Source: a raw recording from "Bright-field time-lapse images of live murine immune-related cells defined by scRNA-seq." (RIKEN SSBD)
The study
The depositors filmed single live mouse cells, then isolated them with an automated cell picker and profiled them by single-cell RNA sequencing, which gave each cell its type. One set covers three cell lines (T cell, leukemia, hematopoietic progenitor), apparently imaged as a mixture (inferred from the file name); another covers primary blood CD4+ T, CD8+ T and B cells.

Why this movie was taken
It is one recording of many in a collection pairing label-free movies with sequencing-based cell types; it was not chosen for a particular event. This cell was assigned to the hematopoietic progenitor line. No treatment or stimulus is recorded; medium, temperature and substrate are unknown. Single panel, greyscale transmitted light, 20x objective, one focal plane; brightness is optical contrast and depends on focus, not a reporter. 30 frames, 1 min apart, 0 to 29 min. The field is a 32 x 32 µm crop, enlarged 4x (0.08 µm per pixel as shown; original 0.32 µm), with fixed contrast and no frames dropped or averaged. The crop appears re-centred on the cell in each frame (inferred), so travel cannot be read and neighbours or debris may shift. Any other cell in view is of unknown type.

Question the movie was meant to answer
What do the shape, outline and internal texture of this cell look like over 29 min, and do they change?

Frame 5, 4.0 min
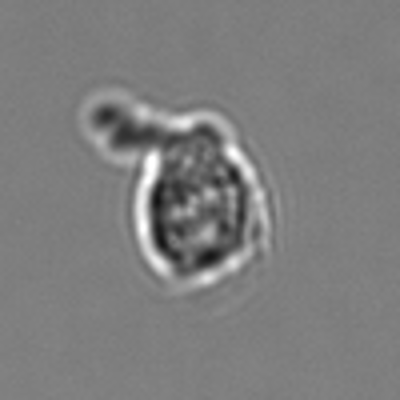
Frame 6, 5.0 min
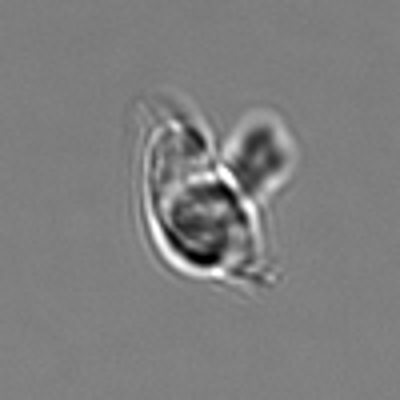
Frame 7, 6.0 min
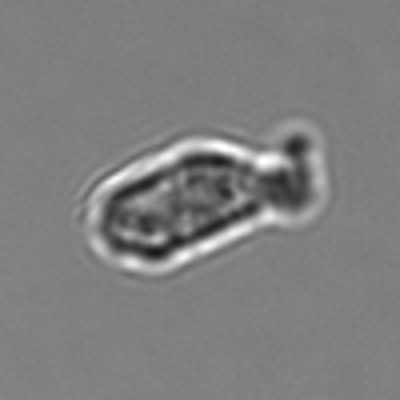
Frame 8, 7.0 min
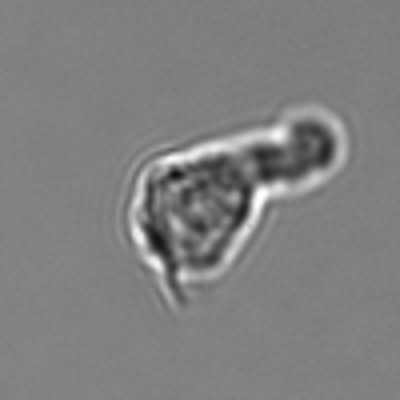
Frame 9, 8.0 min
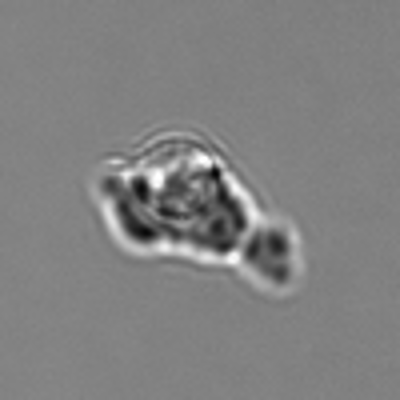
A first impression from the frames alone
The knob keeps the trailing position through repeated turns, with exceptions only at turns, slowing or a near-stall. Frames and tracking: a knob or arm lies more than 120° from the direction of travel in 24 of 28 frames, although the course turns sharply several times (5-6, 8, 10, 14, 17-19 min). The four exceptions (5, 8, 21, 27 min) fall at turns, slowing or a near-stall. Established knowledge: migrating leukocytes carry a uropod at the rear. Inference: the rear is either a lasting structure that steers or follows the turn, or it is rebuilt within about a minute after each turn. At 8 min the bud and knob did not turn together with the earlier process and arm, which argues against simple rigid swivelling there. Which of the two happens, in a progenitor-line cell with no recorded cue, is open.

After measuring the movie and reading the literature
Rear knob stays behind a turning cell
One crawling mouse blood-progenitor-line cell carries a knob that is behind it in 25 of 28 one-minute steps and behind it again a minute after 8 of 9 sharp turns, as expected of an ordinary white-cell tail (uropod), but whether that tail steers or follows was not resolved.

White blood cells that crawl usually carry a rear process, the uropod. The question was whether the knob on this progenitor-line cell keeps the rear place while the cell turns, and what that says about steering.

What could not be tested comes first. No uropod marker was imaged, frames are a minute apart, flow is unrecorded, and no other opened movie shows a knob-bearing cell making sharp turns (0 of 5). Identity, continuity and mechanism are inference.

The geometry is clear in this one cell. The background mottle registers between frames, and mosaics closed five weak links. The cell travels 264 um and ends 127 um away. The knob lies more than 120 degrees from the step just taken in 25 of 28 frames; shuffled directions give about 12. A picker that seeks only the darkest blob outside the body, blind to travel, gives 24 of 28, and circular shifts of the course rank the true alignment first of 28. A cruder picker gives 21. At nine turns of at least 59 degrees the knob is rear to the old course in eight, and one minute later rear to the new course in eight.

Some measurements go the other way. Tracking the knob instead of the body gives 17 of 28. Subtracting twice the mean velocity gives 18, although subtracting the mean itself leaves 25. The knob is unclear in four frames, and the exceptions change with the definition of course.

Steering is unresolved. The body reference suggests a rear that follows; the knob reference reverses the order. In four of nine turns the knob is already rear to the new course at the turn frame. The reader left this open and it remains so.

Processing could matter because the crop is recentred: travel was rebuilt by registration, and a stage or registration error would shift it. The crop centre as reference still gives 25 of 28, nearly still cells in two other movies step only about 0.6 and 1.2 um/min, and a speck stays put in two frame pairs. There is no averaging and no dropped frame.

Of four progenitor-line cells seen, one has the knob. A leukemia cell's knob trails in 19 of 20 faster steps but 2 of 9 slower ones, and its course hardly turns.

The best account is an ordinary uropod. The nearest opened paper, PMC2794375, reports a uropod kept at the rear of migrating CD34+ progenitors; PMC8595366 notes neutrophil U-turns that keep the original front. What is left is a per-minute angle count in one cell.

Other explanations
1. Attached passive tail or cell remnant trailing by drag or adhesion, about 12%. For: it would also lie on the recent path and follow turns. Against: changes between knob, arm, double bead and nearly absent. Bright-field cannot exclude it.
2. Fragment dragged by medium flow, about 4%. For: round cells in two other movies move nearly straight (about 6 um/min in one; above 20 um/min in one poorly tracked), so flow may occur in the dataset; subtracting twice the mean velocity weakens the result to 18/28. Against: subtracting the mean velocity leaves 25/28, 6 um/min in any direction leaves 20-24/28, and the knob turns through all directions.
3. Registration, stage or selection artefact, about 4%. Against: blind picker 24/28; nearly still cells in two other movies step only about 0.6 and 1.2 um/min.
4. Rear rebuilt after each turn instead of one structure: same observation, not decidable at 1 min.
5. Knob as rudder, turning first: not excluded; the timing flips with the reference point.

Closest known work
Nearest, PMC2794375 (opened at search passages): cultured human CD34+ progenitors polarise with leading edge and uropod, and flotillin-2-GFP stays at the uropod during live migration (Video S1). Same: migrating progenitor with a rear uropod. Differs: human primary cells, markers imaged; no knob angle against turns in the passages read. Left as new: only the per-minute angle count through turns in one mouse-line cell.
PMC8595366 (opened at search passages): HL60 cells in channels; says polarised neutrophils often steer the original front in a U-turn rather than repolarise, and that a strong myosin II rear resists reorientation. Same: lasting polarity through course change. Differs: cell type, stimulation, confinement.
PMC2808253 (abstract only): microtubules needed for a stable T-cell uropod and persistent migration.
PMC7010256 (abstract only): 10-38% of purified CLL cells polarise spontaneously in culture; relevant by analogy to finding one polarised cell among four.

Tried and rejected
Plain frame-pair registration left five weak links, resolved by mosaics. Lag analysis for steering versus following: rejected because its sign flips with the reference point. Largest-protrusion picker: differs from hand marks by more than 80 degrees in 9 of 30 frames, taking front processes or other lobes; replaced by the dark-blob picker, within 30 degrees in 27 of 30. Matching the mottle between movies, to learn whether it belongs to camera or dish, found no shared pattern, so this is open. The speck at 17 min could not be located. The permutation test on the leukemia cell was uninformative.

